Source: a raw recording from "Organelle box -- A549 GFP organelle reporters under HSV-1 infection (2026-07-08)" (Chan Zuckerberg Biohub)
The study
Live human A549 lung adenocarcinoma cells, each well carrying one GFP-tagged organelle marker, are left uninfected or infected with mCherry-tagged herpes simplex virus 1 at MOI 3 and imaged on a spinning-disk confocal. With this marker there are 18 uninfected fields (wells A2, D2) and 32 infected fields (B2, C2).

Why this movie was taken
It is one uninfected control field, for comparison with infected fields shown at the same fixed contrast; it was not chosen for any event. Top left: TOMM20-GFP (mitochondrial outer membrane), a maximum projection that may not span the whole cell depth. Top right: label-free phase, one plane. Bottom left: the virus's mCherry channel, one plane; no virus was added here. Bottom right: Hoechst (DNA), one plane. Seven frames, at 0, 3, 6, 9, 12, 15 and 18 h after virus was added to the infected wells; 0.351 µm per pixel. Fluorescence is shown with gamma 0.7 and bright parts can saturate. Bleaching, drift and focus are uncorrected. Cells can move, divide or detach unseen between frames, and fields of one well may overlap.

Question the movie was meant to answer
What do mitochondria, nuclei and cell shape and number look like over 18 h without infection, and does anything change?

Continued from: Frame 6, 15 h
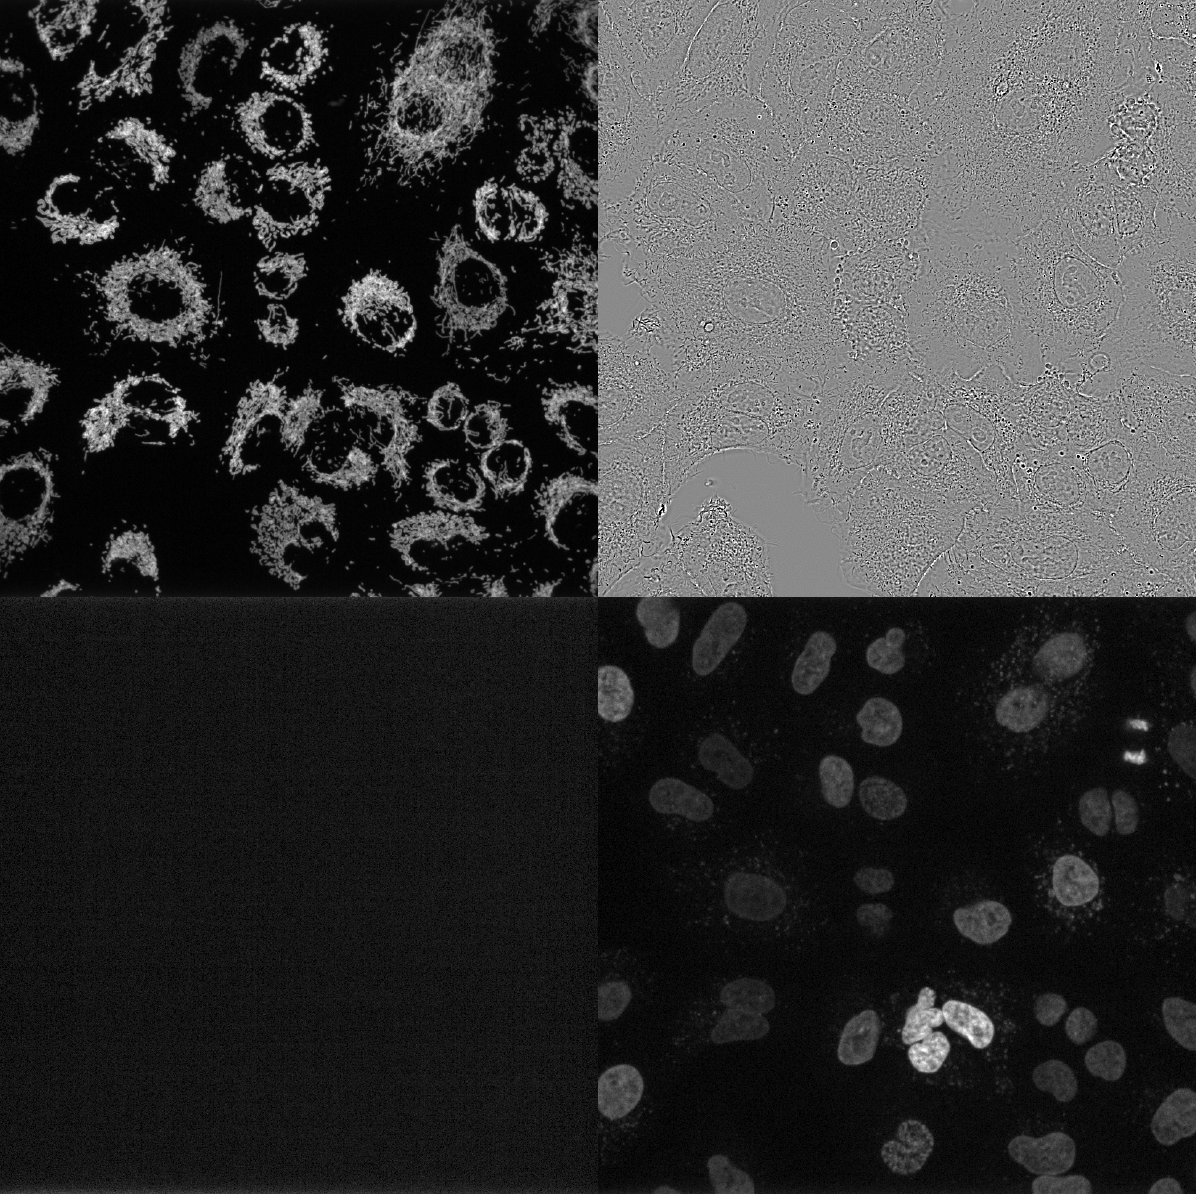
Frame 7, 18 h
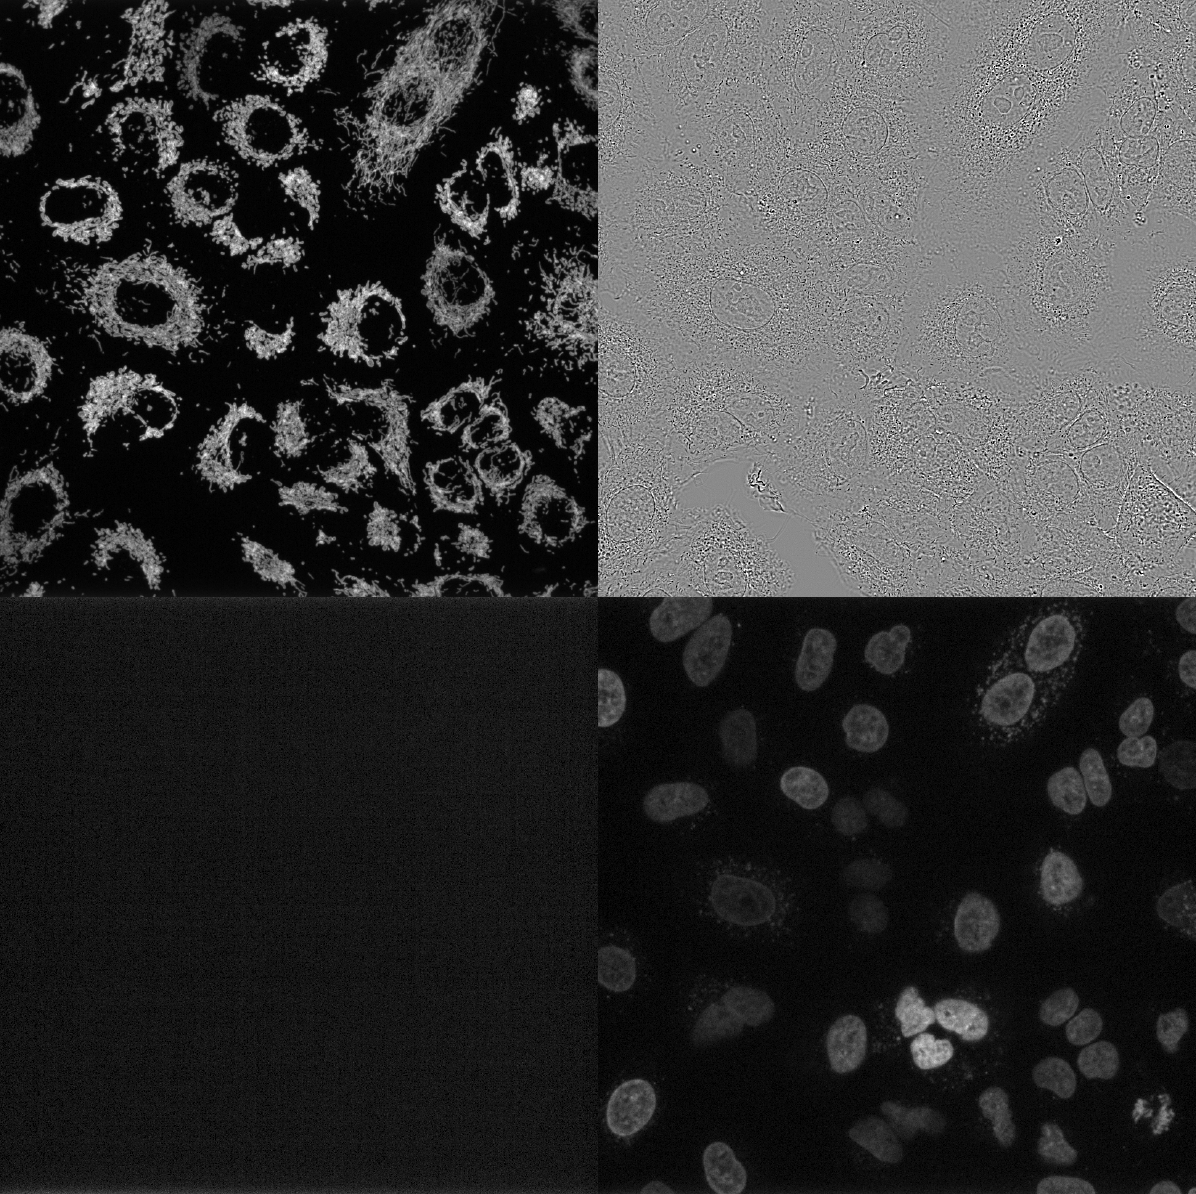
The uninfected culture keeps dividing, and the mitotic cells seen at 15 h have now finished. The telophase cell's chromosome plates have decondensed into two interphase nuclei. The nucleus I read as prophase is now two separate nuclei, supporting that call. Two more single nuclei, one mid-field and one near the lower edge, have probably each become a pair unseen. At lower right another cell has entered mitosis: its chromosomes are condensed and clumped without a nuclear outline, probably prometaphase, ringed by still-tubular mitochondria.

In several daughter pairs, each cell's mitochondria sit on the side facing away from its sister, probably because the network segregates toward the spindle poles and the microtubule-organising centre stays there. The tightly pressed pair now has its mitochondria parted into two masses, favouring new daughters over a binucleate cell.

The large binucleate cell has elongated but keeps its long filaments. With mCherry still at background, the baseline over 18 h is a filling, dividing sheet whose mitochondria rearrange without widespread, lasting fragmentation.

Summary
A549 cells spread, migrate and divide to fill a sheet, while transport, fusion and fission reshape their TOMM20-marked mitochondria. At 0 h the cells sat in islands, most with compact tubules beside or around the nucleus; one large, probably binucleate cell carried long filaments. Two cells probably divided before 3 h. From 3 to 9 h the cells flattened and the islands joined with little gain in nuclei. Mitochondrial clusters became rings, bands or fans, some reversibly, probably as the cytoskeleton rearranged. By 12 h the central gap had closed to a remnant and new daughter pairs appeared. Mitosis itself was seen at 15 h (one late anaphase or telophase cell, another probably in prophase) and at 18 h (one probably in prometaphase). The late-mitotic cell's mitochondria were short fragments shared between both halves, and the compact pair seen at 12 h had spread its tubules again by 15 h. At 18 h a small gap remained at lower left, and the large cell, though elongated, kept its two nuclei and filaments.

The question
Yes, the uninfected cells change substantially. Mitochondria stay mostly tubular outside mitosis but shift between clusters, bands and rings (0, 6, 9, 18 h), and the late sheet has more perinuclear rings. Nuclei become larger and somewhat rounder by 9 h. Visible nuclei, including those cut by the edges, rise from roughly the low thirties at 0 h to the mid-thirties at 9 h and the high forties at 18 h; division explains much of this, but migration across the border also contributes. Open substrate falls from about a third of the field to 14% at 9 h and about 2% at 18 h, with no clear death. Three other control fields, two from a second well, also fill in and gain nuclei. The movie answers clearly for this field, but 3 h steps miss most mitoses, and no unimaged culture isolates imaging effects.

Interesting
1. In this field two probable divisions fall before 3 h, none is evident from 3 to 9 h, and then several occur per interval. Recovery from plating would explain such a lull, but the other control fields argue against a shared one: one D2 field has mitotic chromosomes at 0 h and three mitotic cells at 9 h, and another has two at 3 h. Chance in a small field is the simpler reading. FUCCI reporters and 10-minute imaging across all control fields would test it.

2. Faint Hoechst puncta surround some nuclei, most clearly in the large binucleate cell at 15 and 18 h, and appear in the other control fields too. They could be mitochondrial nucleoids, dye in lysosomes or mycoplasma; TOMM20 does not settle which, because the planes differ. The puncta are clear, their identity is not. TFAM labelling, a lysosomal dye and mycoplasma PCR would separate these.

3. Some lobed nuclei at 0 h are smoother by 9 h, as median nuclear area grows from about 190 to 225 µm². Spreading may flatten nuclei and pull out folds in the envelope, but time since division is a rival cause: the probable new daughters at 3 h are lobed, and one stays so to the end. Both could act together, since nuclei flatten from G1 to S in other cells (PMC6726894). The trend is modest, lobing persists in several nuclei, and single-plane imaging limits it. Confocal stacks with a cell-cycle reporter, on micropatterns of different area and with lamin A/C knockdown or myosin inhibition, would separate them.

